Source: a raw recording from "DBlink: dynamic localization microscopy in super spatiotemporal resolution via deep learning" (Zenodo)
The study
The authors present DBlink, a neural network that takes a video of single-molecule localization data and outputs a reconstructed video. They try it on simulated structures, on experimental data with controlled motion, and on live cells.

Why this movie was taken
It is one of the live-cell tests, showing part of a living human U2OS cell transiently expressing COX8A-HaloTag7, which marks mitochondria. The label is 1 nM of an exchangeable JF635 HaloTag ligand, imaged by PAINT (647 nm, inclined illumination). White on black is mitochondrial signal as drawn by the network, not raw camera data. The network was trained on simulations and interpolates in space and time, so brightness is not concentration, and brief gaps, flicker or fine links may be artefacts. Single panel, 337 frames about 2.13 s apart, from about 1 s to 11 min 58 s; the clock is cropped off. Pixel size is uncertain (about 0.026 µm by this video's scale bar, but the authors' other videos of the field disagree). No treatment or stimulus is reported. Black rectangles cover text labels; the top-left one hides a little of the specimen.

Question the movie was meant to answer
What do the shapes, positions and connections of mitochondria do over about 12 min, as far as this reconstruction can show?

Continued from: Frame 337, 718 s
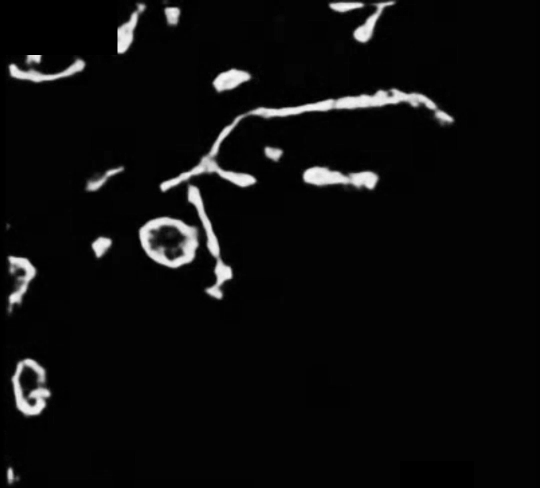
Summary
Mitochondria in this U2OS cell work as separate tubules and rings that hold local positions, move in bursts and keep swapping contacts. In other cells, motors, DRP1, mitofusins and OPA1 drive such changes; none is labelled here. Early on, gaps and bridges came and went within tens of seconds. The large ring joined a neighbouring tubule at about 178-187 s and took it into its rim by about 229 s as its hole nearly doubled in area. The rod and a small tubule, probably its former side branch, met at about 398 s and formed a three-way junction that lasted to the end despite brief fraying. The large ring opened at about 445-453 s, swung out into a branched tubule by 532 s and parted into two at about 566-573 s. One half then curled into a new closed ring by 714 s. The long arch's tail lost its neck between about 477 and 500 s, then moved independently, away from the break. The upper ring, partly outside the field, lost its round shape by about 654 s. Mitochondria probably remodel like this to share or segregate contents, but no function was measured.

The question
The movie answers the question partly. It clearly shows bending, mostly local movement and shape change: compare the frames at 1, 315, 573 and 718 s. Connections are less certain. Two separations persist and probably reflect division: the arch's tail, with its gap visible at 573 and 718 s, and the large ring's halves, apart except for faint contacts at 701-707 s. The best fusion candidates are the tubule taken into the large ring, separate at 163 s and gone at 253 s, and the rod's junction, present at 573 and 718 s. Most other links reversed, including the rod's thread to the arch. A sampling gap, overlap or blended motion could imitate either event, and content mixing was not tested. Distances depend on an uncertain scale.

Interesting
1. A mitochondrial ring can probably grow by taking in a tubule, turn into a tubule and close again. The large ring widened, opened, unfolded and divided, and one half closed again as its stem shortened. I am fairly confident of the shape sequence, less so that the ring is a true doughnut. Volumetric imaging of matrix and outer membrane would separate doughnut, cup and swollen body.

2. The arch's tail parted near its tightest bend, apparently farther along the slender curve than the early break, which closed. Curvature or tension may favour division there; with one event, this is a guess. Imaging DRP1, ER and actin, and measuring curvature before many divisions, would test it.

3. Mitochondria pause, then jump about 0.6-1 µm within seconds (if the scale holds), as the upper ring did between 242 and 249 s. Motor pulling or tether release could explain this. I am moderately sure the displacements are real, but their abruptness could come from the reconstruction. Fast conventional imaging with labelled microtubules, before and after nocodazole or motor inhibition, would test it.

